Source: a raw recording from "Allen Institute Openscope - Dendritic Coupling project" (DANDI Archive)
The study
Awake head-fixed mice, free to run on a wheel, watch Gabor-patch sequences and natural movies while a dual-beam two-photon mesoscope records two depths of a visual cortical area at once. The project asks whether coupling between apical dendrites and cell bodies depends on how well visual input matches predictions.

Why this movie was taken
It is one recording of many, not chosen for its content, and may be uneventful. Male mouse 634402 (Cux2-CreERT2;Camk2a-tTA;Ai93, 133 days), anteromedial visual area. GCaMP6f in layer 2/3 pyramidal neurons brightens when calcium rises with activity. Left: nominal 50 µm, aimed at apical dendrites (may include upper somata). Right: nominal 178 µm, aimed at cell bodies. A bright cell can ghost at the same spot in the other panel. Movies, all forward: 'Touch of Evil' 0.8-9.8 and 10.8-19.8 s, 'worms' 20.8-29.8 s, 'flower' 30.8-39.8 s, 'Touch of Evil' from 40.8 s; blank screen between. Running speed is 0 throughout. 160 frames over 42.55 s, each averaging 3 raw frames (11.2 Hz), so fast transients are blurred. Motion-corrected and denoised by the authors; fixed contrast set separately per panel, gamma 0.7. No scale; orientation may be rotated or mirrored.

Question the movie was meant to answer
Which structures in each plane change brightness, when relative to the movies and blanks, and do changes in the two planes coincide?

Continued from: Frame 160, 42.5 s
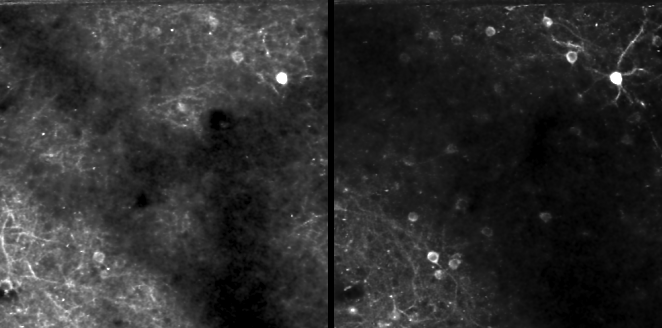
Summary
Layer 2/3 pyramidal neurons integrate basal and apical input. Their spikes raise somatic calcium and can back-propagate into dendrites. Here activity was sparse: most somata and the dendritic mesh stayed nearly steady, while a few cells produced strong bursts and others brief, isolated ones.

One lower-cluster neuron burst at 6.4 and 16.3 s, both bursts starting 5.3 s into a complete 'Touch of Evil' showing. Thin processes lit with both bursts and faded before its soma.

A neuron nearer the upper margin dominated later. It brightened around the movie ends at 19.8 and 30.0 s, weakly near 40 s, then burst strongly at 22.5, 32.4 and 42.3 s, 1.5-1.7 s into the next movie. In these later bursts its deep branches and several shallow dendritic stretches brightened together, then dimmed before its saturated soma visibly did. Back-propagating spikes probably contributed. Its ring-shaped neighbour fired separately at 31.6 s.

Small shallow dendrites also had brief events of their own at 4.8, 20.6-21.7 and 34.3-36.4 s. Mid-'worms' and late 'flower' were otherwise quiet.

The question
The movie answers this partly. Deep somata and their branches, and shallow dendritic stretches, change brightness; no population-wide onset, offset or blank response appears. The clearest coincidence between planes surrounds the upper-margin neuron: at 22.5-23.3, 32.6-33.5 and 42.5 s the same shallow stretches rise with its deep branches, and in the first two episodes they fall together. The coincidence is not fixed. At 19.8 s its deep branches were as bright as at 22.5 s, yet these stretches hardly changed, and the smaller 30.0 s burst also left them dark. In other work, about 40% of somatic events in layer 5 cells attenuate before the tuft (PMC6974354). Dendrites in the lower corner also lit in both planes at 19.8 s.

Shallow bodies over deep somata rise with at most about a third of the deep change, and weak deep events often leave no copy, as ghosts would. The stretches are offset from the deep branches and far brighter than such copies, so ghosting alone is unlikely, but no continuous path proves parentage. Saturation hides somatic peaks, and no prediction or mismatch condition can be compared.

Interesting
1. The upper-margin neuron repeatedly fired near movie ends and again about 1.7 s into three successive, different movies, but not after the first two onsets. Lower-corner shallow dendrites shared the 22.5, 32.4 and 42.3 s timing, and a lower-cluster cell fired 2.2-2.7 s into three movies. These could signal transitions, depend on recent history or follow arousal. Activity in several structures rose just before the 19.8 s offset, which argues against a pure offset response. The pattern is clear; its cause is uncertain. Shuffled movie order, varied blank lengths and pupil recording would test this.

2. The lower-cluster neuron burst at almost the same time in both complete 'Touch of Evil' showings, with a separate group of shallow spots across the field also active both times. They may prefer one scene. With only two repeats, confidence is low to moderate. Many repeats, plus the scene shown alone or moved in time, would separate scene preference from elapsed time.

3. The upper-margin neuron's bursts lit the shallow stretches on some occasions and not others. Burst strength, local inhibition or coincident apical input could gate the spread, but parentage is unproven; confidence is moderate. Sparse labelling with fast volumetric imaging of soma and tuft, with single-beam controls for ghosts, would decide. It would also show whether shallow dendrites that lit alone at 34.5 and 35.9 s had local events.

